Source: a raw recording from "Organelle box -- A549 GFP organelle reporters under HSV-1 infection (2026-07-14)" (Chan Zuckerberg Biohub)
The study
Live A549 human lung adenocarcinoma cells, each well carrying one GFP-tagged organelle marker, are left uninfected or infected with mCherry-tagged herpes simplex virus 1 (HSV-1) at MOI 3 and imaged every 3 h on a spinning-disk confocal.

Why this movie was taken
It is one of 18 uninfected control fields (wells A4, B4) for this marker, to set beside 32 infected fields (wells C4, D4). No virus was added here. Top left: GFP-tagged MAP1LC3B, a marker for autophagosomes, as a maximum projection that may not span the cells' whole depth. Top right: label-free phase, one plane. Bottom left: the channel for the virus's mCherry, one plane. Bottom right: Hoechst (DNA), one plane. Seven frames at 0, 3, 6, 9, 12, 15 and 18 h, timed from virus addition to the infected wells; 0.351 µm per pixel. Cells can move, divide or detach unseen between frames. Fluorescence uses fixed contrast and gamma 0.7, so the brightest parts can saturate; bleaching, drift and focus are uncorrected. The field was not chosen for what it shows and may be uneventful.

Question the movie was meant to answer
Without virus, how do the GFP-MAP1LC3B signal, the cells and their nuclei look over 18 h, and do they change?

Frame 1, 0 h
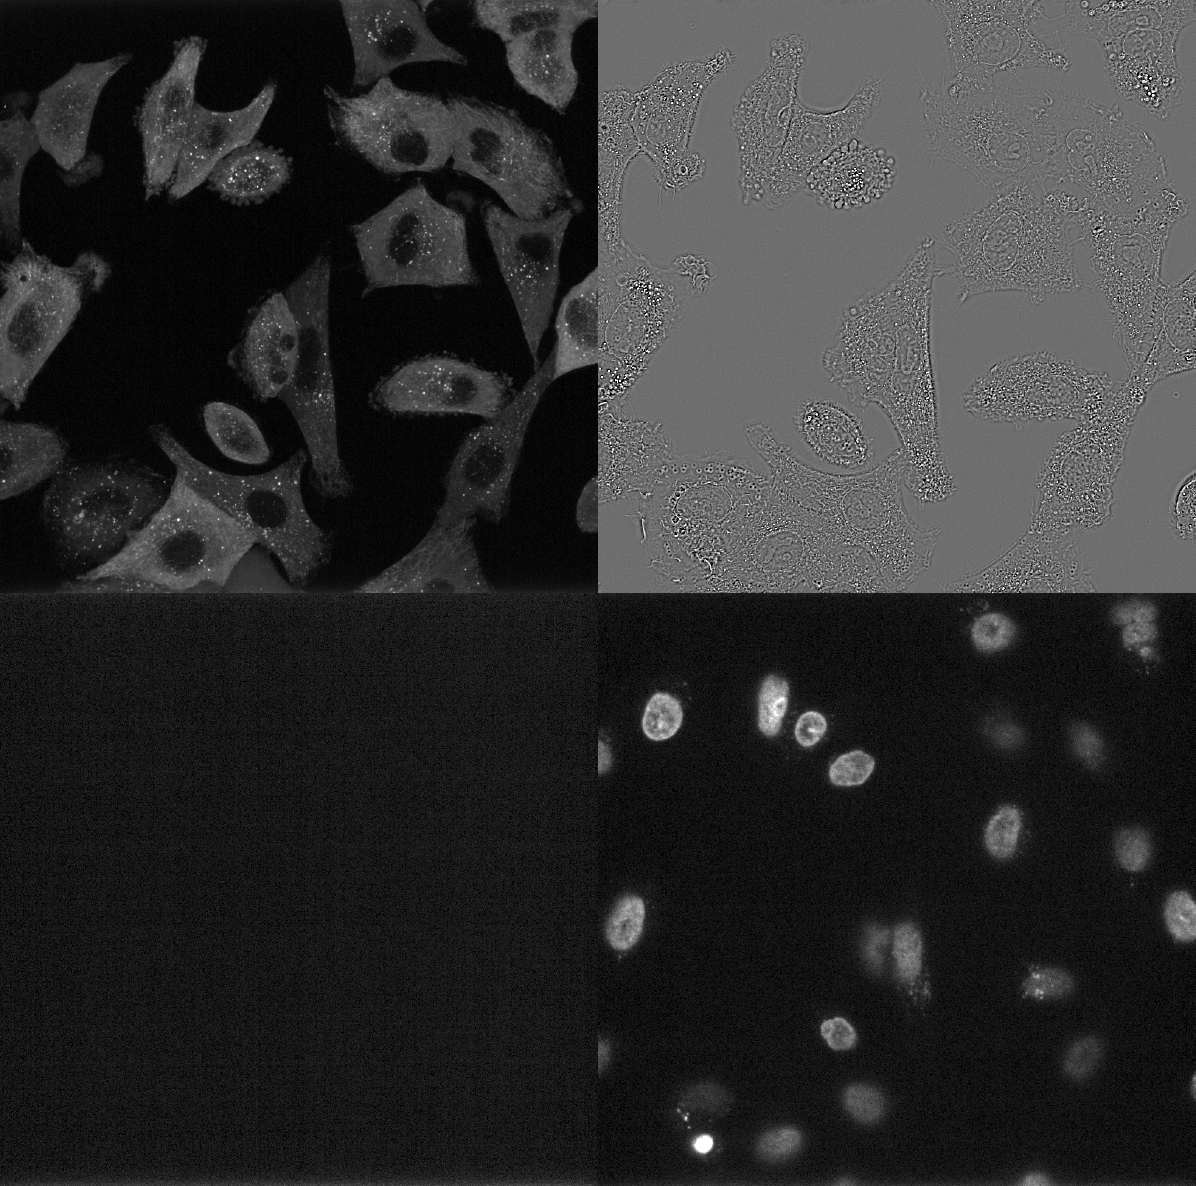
These are A549 lung adenocarcinoma cells carrying GFP-MAP1LC3B, which reports autophagy in two forms. Unconjugated LC3 (LC3-I) is spread through the cytoplasm. When autophagy starts, LC3 is joined to phosphatidylethanolamine on forming autophagosomes, so it gathers into puncta that fuse with lysosomes and are degraded. A punctum count therefore reflects formation minus clearance, and cannot give flux by itself. HSV-1 is known to interfere with autophagy, for example through ICP34.5 binding Beclin 1, so these virus-free cells set the baseline for puncta, shape and nuclei.

At 0 h the cells are subconfluent, mostly spread and polygonal or elongated, with open space to move into. Most combine a diffuse cytoplasmic GFP pool, weaker over the nucleus, with scattered puncta, consistent with basal autophagy. Cells differ: a compact cell with a blebbed margin, touching a spread pair, is rich in puncta, while a smooth oval cell shows few. The blebbed cell's nucleus is intact, so it may be reattaching or stressed rather than dying.

Most nuclei are oval interphase nuclei; one is lobed, and no mitotic figure is clear. Hoechst specks beside some nuclei may be dye in lysosomes or DNA fragments. One intensely bright, compact body is probably a condensed dead nucleus. The mCherry channel is empty, as expected without virus.

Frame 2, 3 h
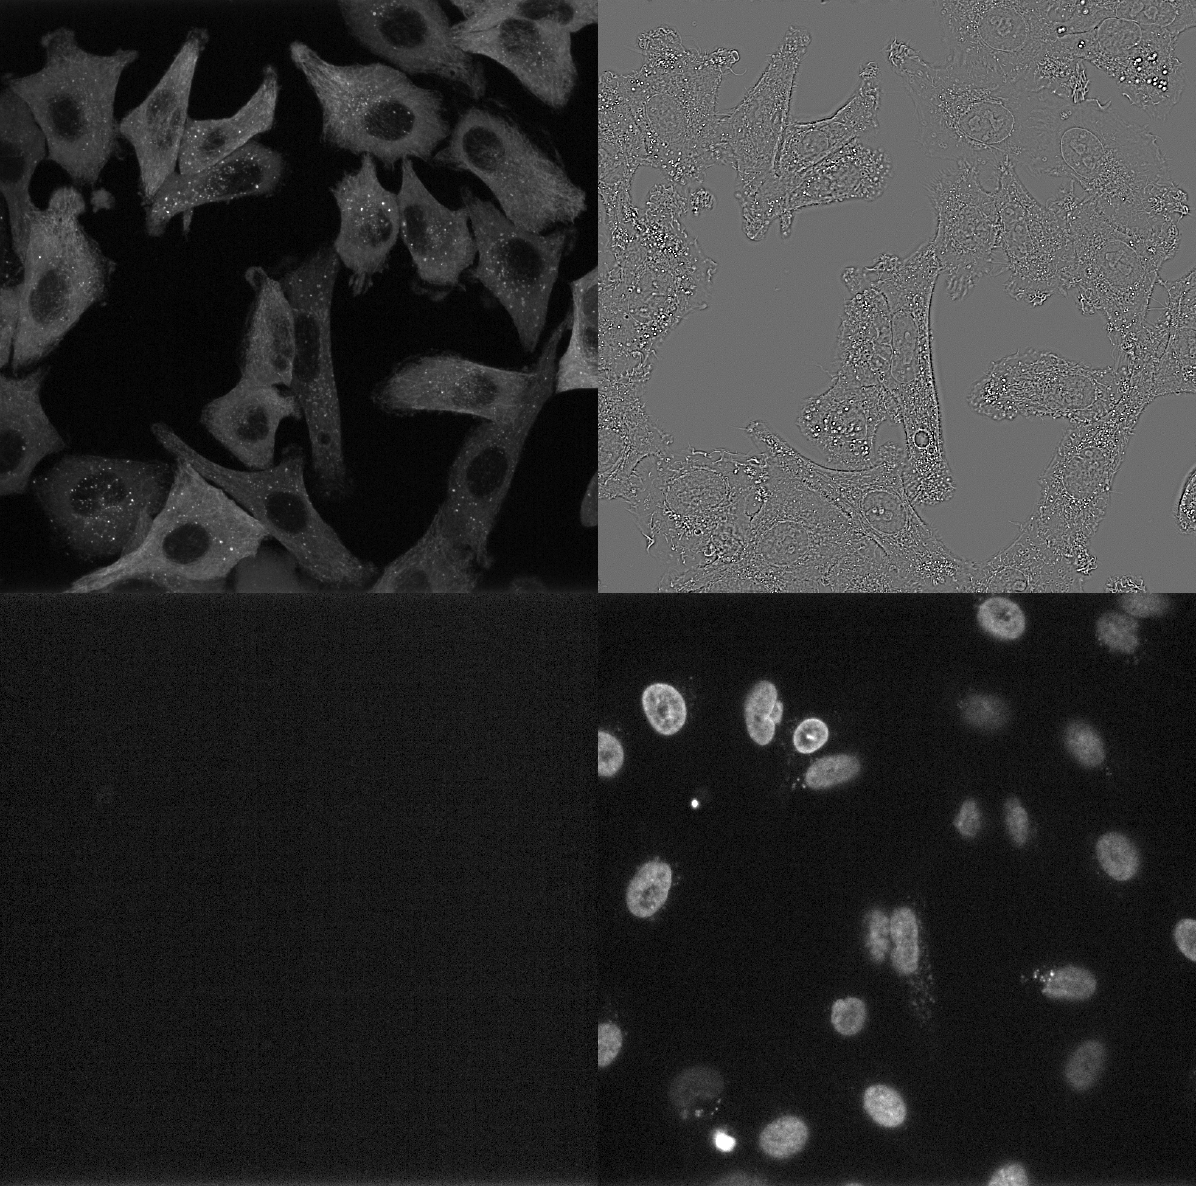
The uninfected cells are spreading, moving and proliferating. The polygonal cell below the spread pair has been replaced by two smaller neighbours with small, paired nuclei, each about half the area of the earlier one, so it most likely divided between frames, although mitosis itself was not caught. Both daughters carry GFP-MAP1LC3B puncta, either inherited or newly formed.

The blebbed cell has flattened and elongated against its neighbours with its nucleus intact, which supports reattachment or recovery over death. The smooth oval cell has also spread, so its rounding was reversible too; adhesion and actin-driven protrusion probably underlie both changes.

The diffuse pool and a similar total of puncta persist, consistent with continuing basal turnover, but the brightest puncta have fallen by about a third. Flattening of compact cells, bleaching or clearance could each contribute, so flux remains unknown. In the left-hand cell of another spread pair, the one the blebbed cell touches, the nucleus now shows a small side lobe.

A small, intensely Hoechst-bright speck now lies with debris below the upper-left cell, probably condensed DNA from a dead cell. A barely visible smudge there in the mCherry channel is most simply autofluorescence, since no virus was added.

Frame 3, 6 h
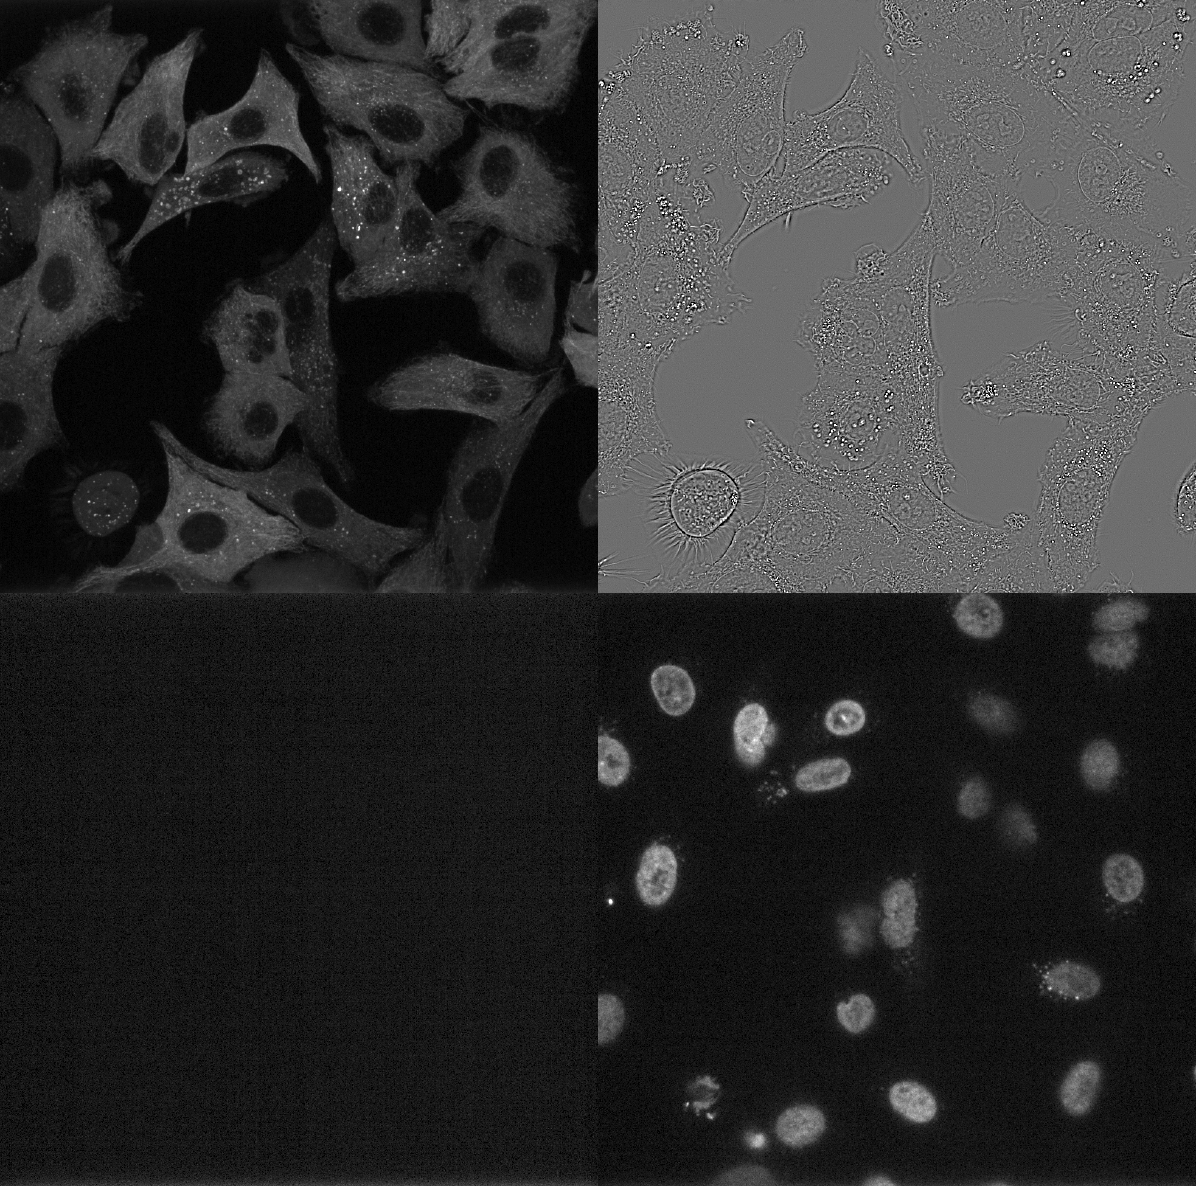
A cell at the lower left has entered mitosis. At 3 h it was flat with a large, faint nucleus; now it is a smooth sphere held by radiating retraction fibres, its Hoechst signal is an irregular clumped mass, and GFP-MAP1LC3B no longer leaves a clear nuclear void. This fits prometaphase, with condensed chromosomes and the nuclear envelope broken down. Apoptosis is less likely without blebbing or compact nuclear fragments. Its bright puncta have dropped to about a third; in other cell lines LC3 puncta also fall in early mitosis although flux stays active (PMC5129964), but rounding alters how they project.

Autophagy is diverging between cells. The two presumed daughters have spread against each other and now carry larger, brighter puncta, as does the formerly blebbed cell, while a neighbour on their right has lost most of its puncta. Each could reflect altered formation or slower or faster clearance, so no field-wide trend emerges.

The debris below the upper-left cell has gone, along with the faint mCherry smudge, supporting debris autofluorescence. A similar Hoechst speck now lies over a cell nearer the left edge, so the fragment may have moved rather than been cleared. The large condensed body beside the mitotic cell has shrunk and dimmed, as expected of a dead nucleus.

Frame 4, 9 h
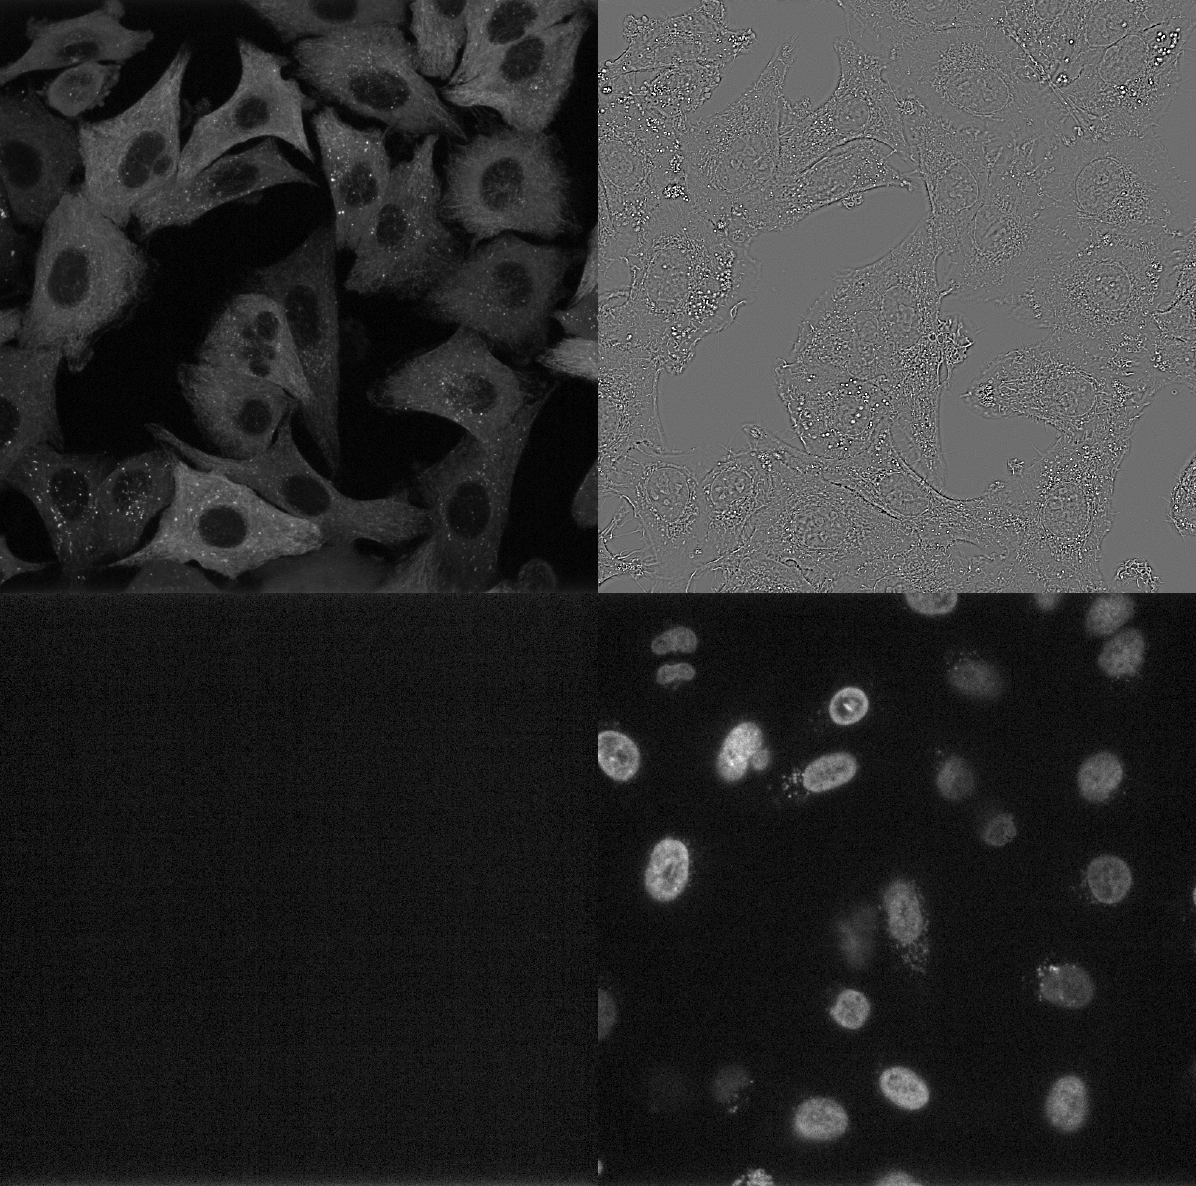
The uninfected cells are still cycling. The mitotic cell at the lower left has been replaced by two spread, flattened neighbours, which confirms that it was dividing rather than dying. The upper-left cell has apparently divided too: two small, indented nuclei lie side by side in a pair of compact cells. They probably exited mitosis recently, though the division fell between frames.

The lower-left daughters carry many bright perinuclear GFP-MAP1LC3B puncta, while the upper-left pair has few. Division alone therefore does not predict puncta load; time since division may matter.

Puncta have become smaller or fewer in the formerly blebbed cell and dimmer in the 3 h daughters, so their 6 h accumulation was transient. Clearance probably overtook formation. A cell on the right has spread and gained puncta on the same side of its nucleus as its Hoechst specks, consistent with a shared lysosomal region, though co-localisation is unproven.

The mCherry channel stays empty.

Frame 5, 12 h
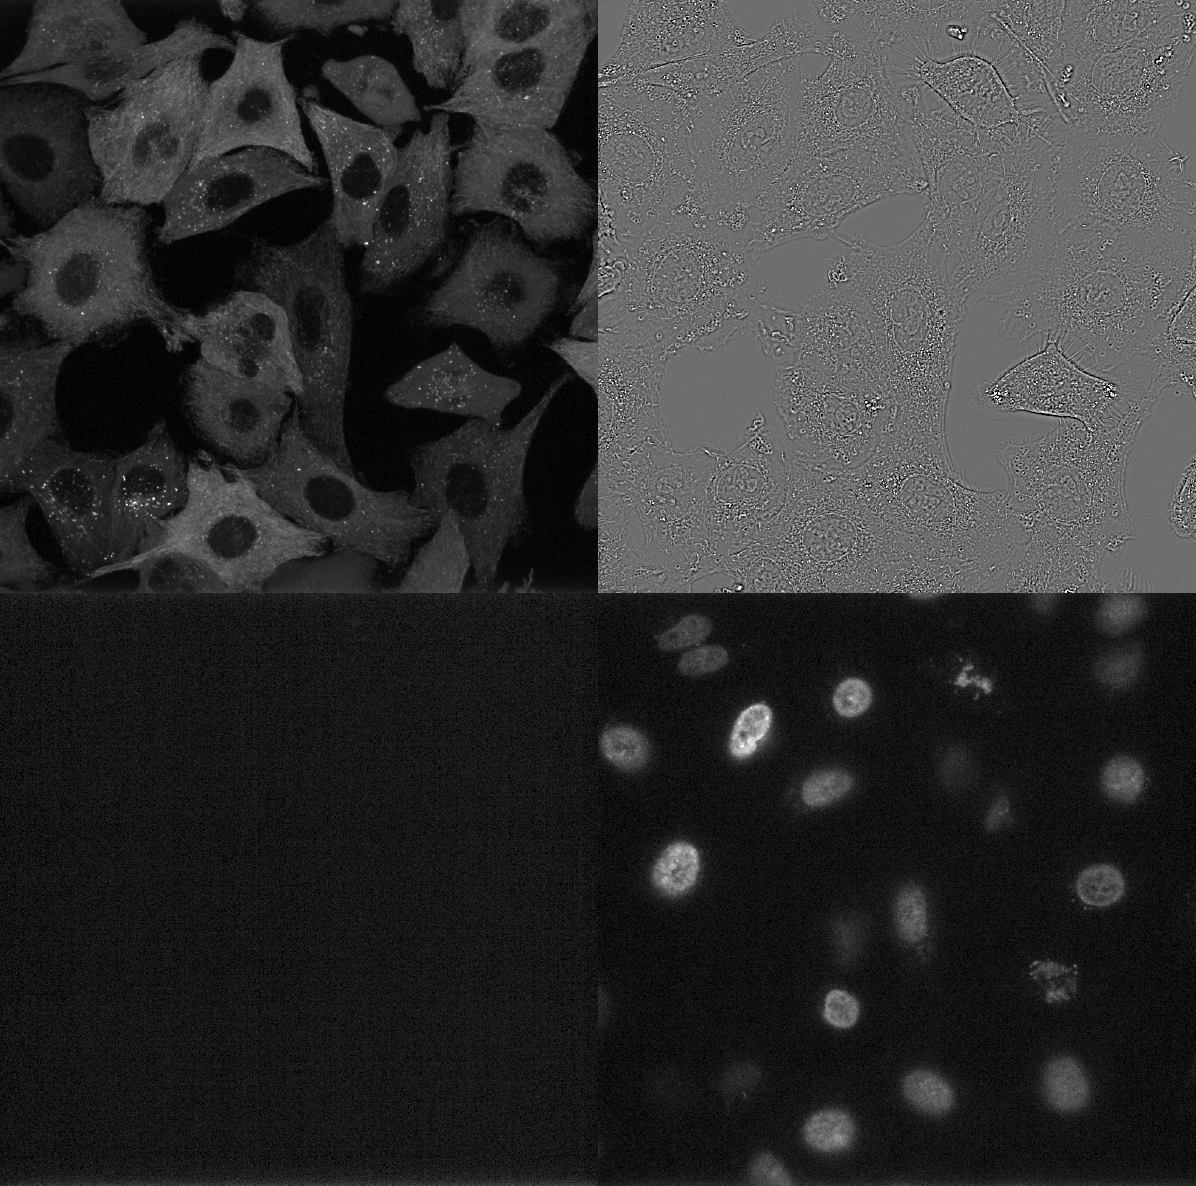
Two more cells are entering mitosis. The large flat cell at the upper right of centre and the right-hand cell with perinuclear Hoechst specks have both contracted into compact, angular bodies with thick phase edges and retraction fibres. Their Hoechst signal is now irregular clumps and strands, and GFP-MAP1LC3B no longer leaves a clear nuclear void, so the envelope has probably broken down. This fits prometaphase with rounding incomplete; apoptosis is less likely without blebbing.

The right-hand cell keeps many GFP-MAP1LC3B puncta, now spread across its middle, whereas the other has few. Mitosis therefore does not require puncta to clear first, although these may be older structures rather than new ones.

The lower-left daughters carry larger, brighter perinuclear puncta, suggesting formation or retention is outpacing clearance. The upper-left daughters have spread and their nuclei have enlarged and smoothed, yet their puncta remain sparse. Both pairs formed between 6 and 9 h, which weakens my suggestion that time since division explains puncta load.

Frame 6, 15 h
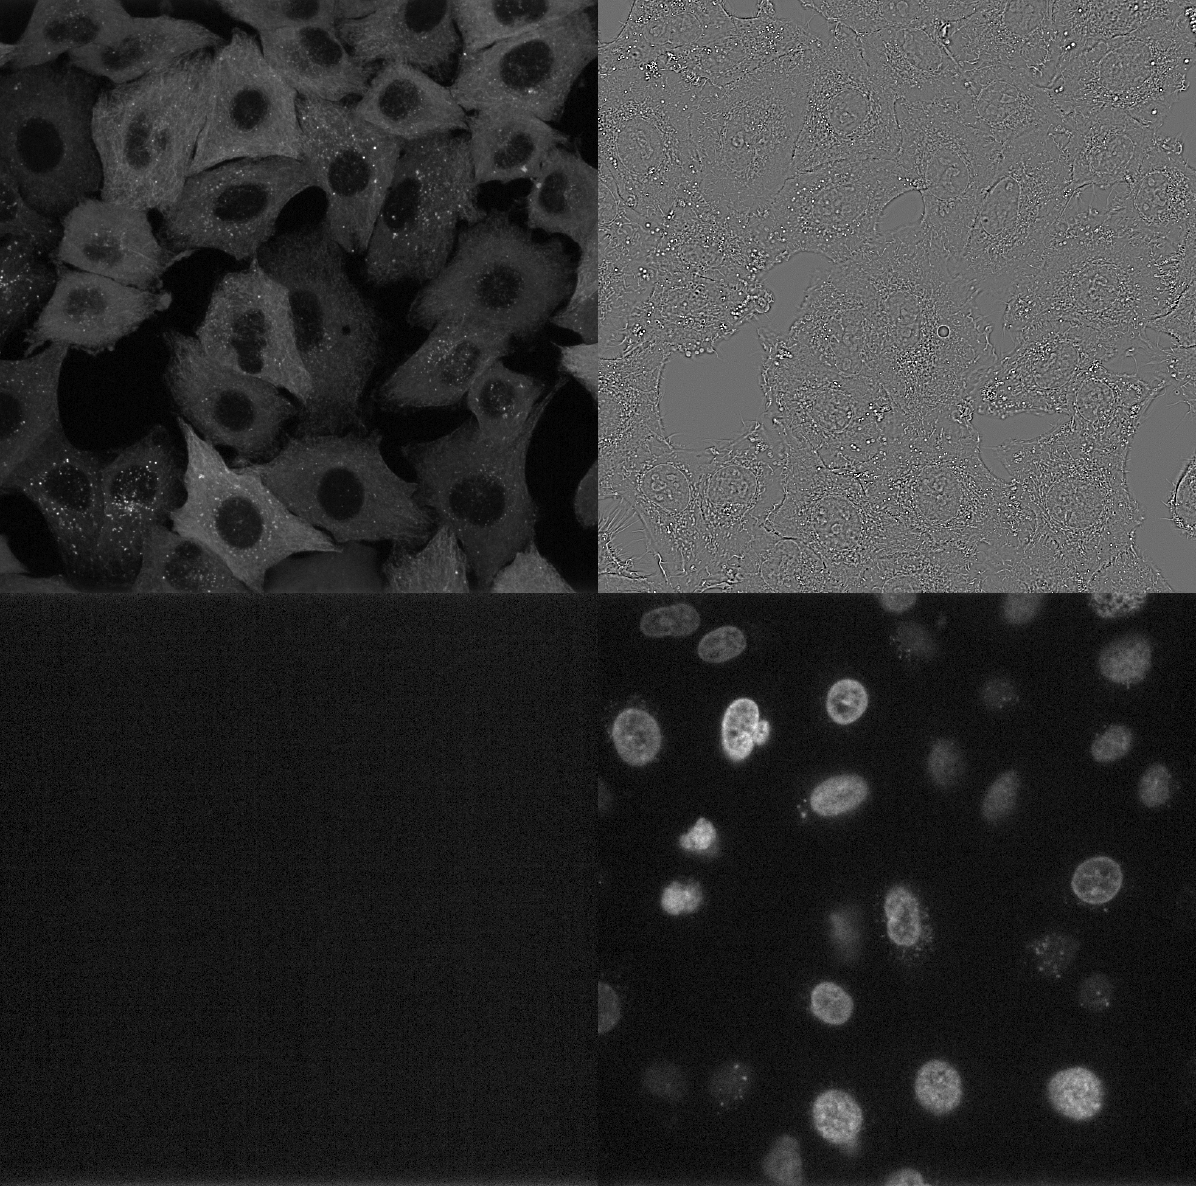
Four divisions finished in these three hours, so the uninfected culture is proliferating well. The right-hand prometaphase cell has become two adjoining cells, and two new small cells near the former site of the upper-right mitotic one are probably its daughters, supporting mitosis over death. The large left-hand cell has been replaced by a stacked pair with small, bright, lobed nuclei and poorly defined GFP voids, so their nuclei are probably still re-forming after mitosis. A far-right interphase cell now appears as two spread cells, its mitosis missed. Another cell, cut by the upper-right edge, is probably in prophase: its Hoechst signal has become coarse and patchy inside a nuclear outline that still excludes GFP.

Both right-hand daughters carry GFP-MAP1LC3B puncta and Hoechst specks, consistent with their mother's autophagic and lysosomal structures being shared out. The left-hand pair shows few bright puncta, as its mother did. The lower-left daughters remain rich in bright puncta, so their load is persistent rather than transient.

The left cell of the upper-left spread pair still has a small nuclear side body, first seen as a lobe at 3 h, with its own GFP void. The mCherry channel shows no cell-filling signal, only a very faint smudge on phase-bright debris.

